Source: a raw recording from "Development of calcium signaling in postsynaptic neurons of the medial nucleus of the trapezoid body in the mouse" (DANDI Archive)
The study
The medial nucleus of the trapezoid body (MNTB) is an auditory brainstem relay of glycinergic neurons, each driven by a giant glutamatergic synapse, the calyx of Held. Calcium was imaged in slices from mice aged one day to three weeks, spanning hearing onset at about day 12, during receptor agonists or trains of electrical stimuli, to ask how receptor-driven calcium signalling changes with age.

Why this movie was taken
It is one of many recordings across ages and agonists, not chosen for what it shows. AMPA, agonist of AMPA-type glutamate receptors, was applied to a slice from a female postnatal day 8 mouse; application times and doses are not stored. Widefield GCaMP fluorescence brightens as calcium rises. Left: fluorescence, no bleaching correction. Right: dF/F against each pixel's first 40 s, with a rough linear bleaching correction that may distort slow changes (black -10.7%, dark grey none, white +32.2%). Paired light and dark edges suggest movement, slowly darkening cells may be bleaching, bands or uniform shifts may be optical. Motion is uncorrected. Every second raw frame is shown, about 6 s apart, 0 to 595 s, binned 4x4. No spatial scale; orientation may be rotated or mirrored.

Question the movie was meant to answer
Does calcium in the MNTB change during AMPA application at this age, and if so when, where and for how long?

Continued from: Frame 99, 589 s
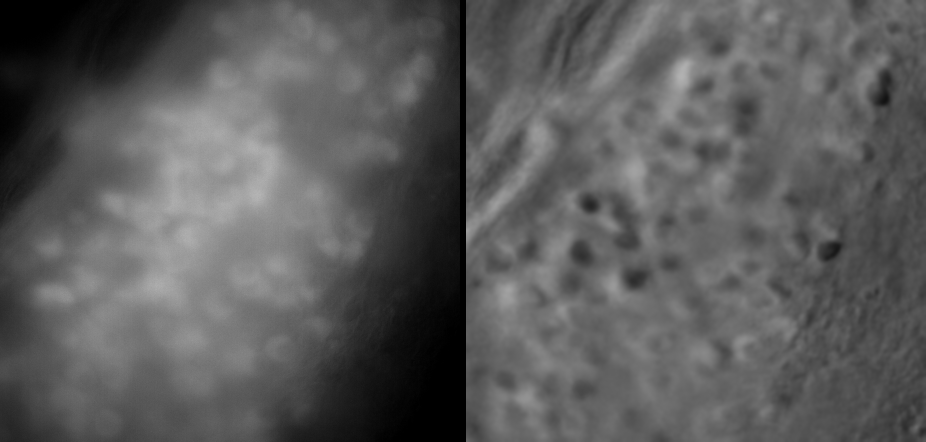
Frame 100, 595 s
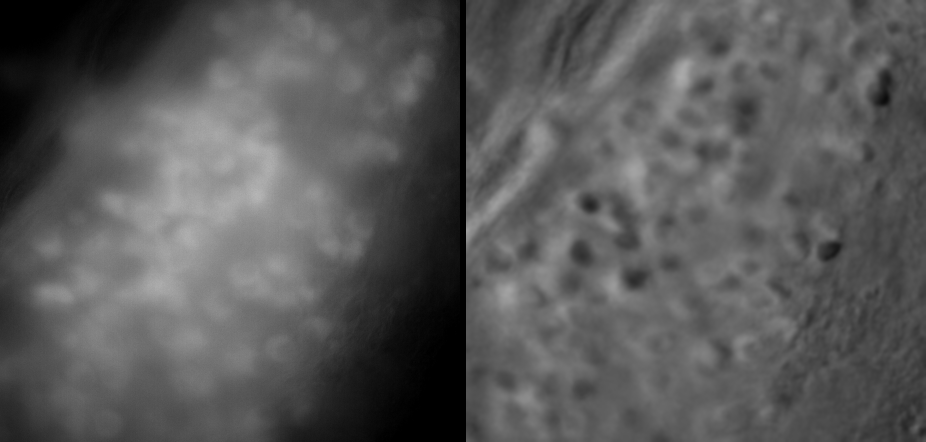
The principal neurons end the recording quiet, with no soma gaining or losing calcium signal over these last 6 s. The silent somata of the dark cluster keep their shape and contrast, as do the pale spot above the central cluster and the paired edges of the flank soma. A further 1% fall in dF/F at the upper and lower margins spares the middle of the nucleus and spans cells and cell-poor tissue alike, so it looks optical.

The single slow response described earlier stands, with no late second rise, but the centre of the nucleus ends a few percent above its pre-AMPA signal, so full recovery is not shown. This interval cannot show whether AMPA has gone or whether its receptors remain desensitized, since both could leave the neurons quiet. In the dark cluster, two cells did brighten with the population and at least three did not; bleaching or focus drift could have hidden a small response in those three, so they are not proof that some postnatal day 8 neurons lack functional AMPA receptors.

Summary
MNTB principal neurons normally receive glutamate from one calyx of Held; bath AMPA instead acts on their receptors directly. Calcium then probably enters through voltage-gated channels opened by depolarization, perhaps also through calcium-permeable AMPA receptors, while extrusion and buffering lower it. For the first 138 s, only scattered neurons showed slow, independent rises. Between 138 and 150 s many somata rose together, and by 168 s most of the nucleus had joined; an apparent pause at the lower end at 162 s was optical. Central and upper cells peaked at about 186 s and the lower end at 192 to 198 s, with a typical soma near 23% above baseline, as diffuse signal filled in between cells. A few late neurons kept gaining to about 222 to 246 s. Signal then fell to half by about 325 s, and somata lost their extra brightness over their surroundings by about 337 s. A diffuse remainder, a quarter to a third of the rise at 415 s, faded slowly to the end without a second response. AMPA washout, receptor desensitization or channel inactivation could each explain the decline. Steady tissue drift, focus loss and bleaching blur the late record, so the final resting level is uncertain.

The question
The movie largely answers it. Calcium very probably rises in many, but not all, MNTB principal neurons at postnatal day 8: the 162 s frame shows bright, soma-shaped gains in both fluorescence and dF/F that were absent at 0 s. The rise begins between 138 and 150 s, is strongest in the central and upper nucleus, peaks at about 186 to 198 s, and keeps about 60% of its size at 258 s. The soma-specific part lasts roughly three minutes; the broad signal is still above its pre-AMPA level at 415 s and, less so, at 595 s, and no renewed response appears. Application times are not stored, so attribution to AMPA rests on the synchrony and on five other AMPA recordings from this study, in which the population signal also starts to rise at about 125 to 155 s. Diffuse signal, late somatic undershoot and exact duration remain uncertain because of scattered light, drift and bleaching correction.

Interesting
First, a cluster of somata, some among the brighter cells at 0 s, stayed dark in dF/F, but they were not alike. Two of them brightened clearly over their surroundings in the fluorescence, so dF/F hid their response behind high starting brightness and dimming. At least three did not, beside responding neighbours. One of these three, and a soma in the central cluster, had shown a spontaneous calcium rise in the first 40 s, so they could signal calcium yet did not visibly respond to AMPA. They may have few AMPA receptors, be shunted or already inactivated; bleaching or movement could mask small rises. Confidence is moderate that they differ, low on why. Patch recording with local AMPA and a calcium-insensitive reference dye would test it.

Second, the tissue slid steadily by about a third of a soma width, softened, and spread by roughly 2% without reversing. Drift and softening were already under way before the response, and spreading continued long after its peak. AMPA-driven swelling could contribute, but slow mechanical or focus drift is likelier, because other AMPA slices do not spread in the same way. Confidence is low. Transmitted-light z-stacks with a calcium-insensitive marker, with and without an AMPA receptor blocker, would decide.

Third, before the synchronous rise, scattered neurons showed independent rises over tens of seconds. The earliest are probably intrinsic activity or calcium-store release; those that began from about 90 s and stayed raised could be sensitive early responders to AMPA. Confidence is moderate to high that they are real, low on mechanism. Longer drug-free recordings with tetrodotoxin, glutamate-receptor blockers or store depletion would separate these.

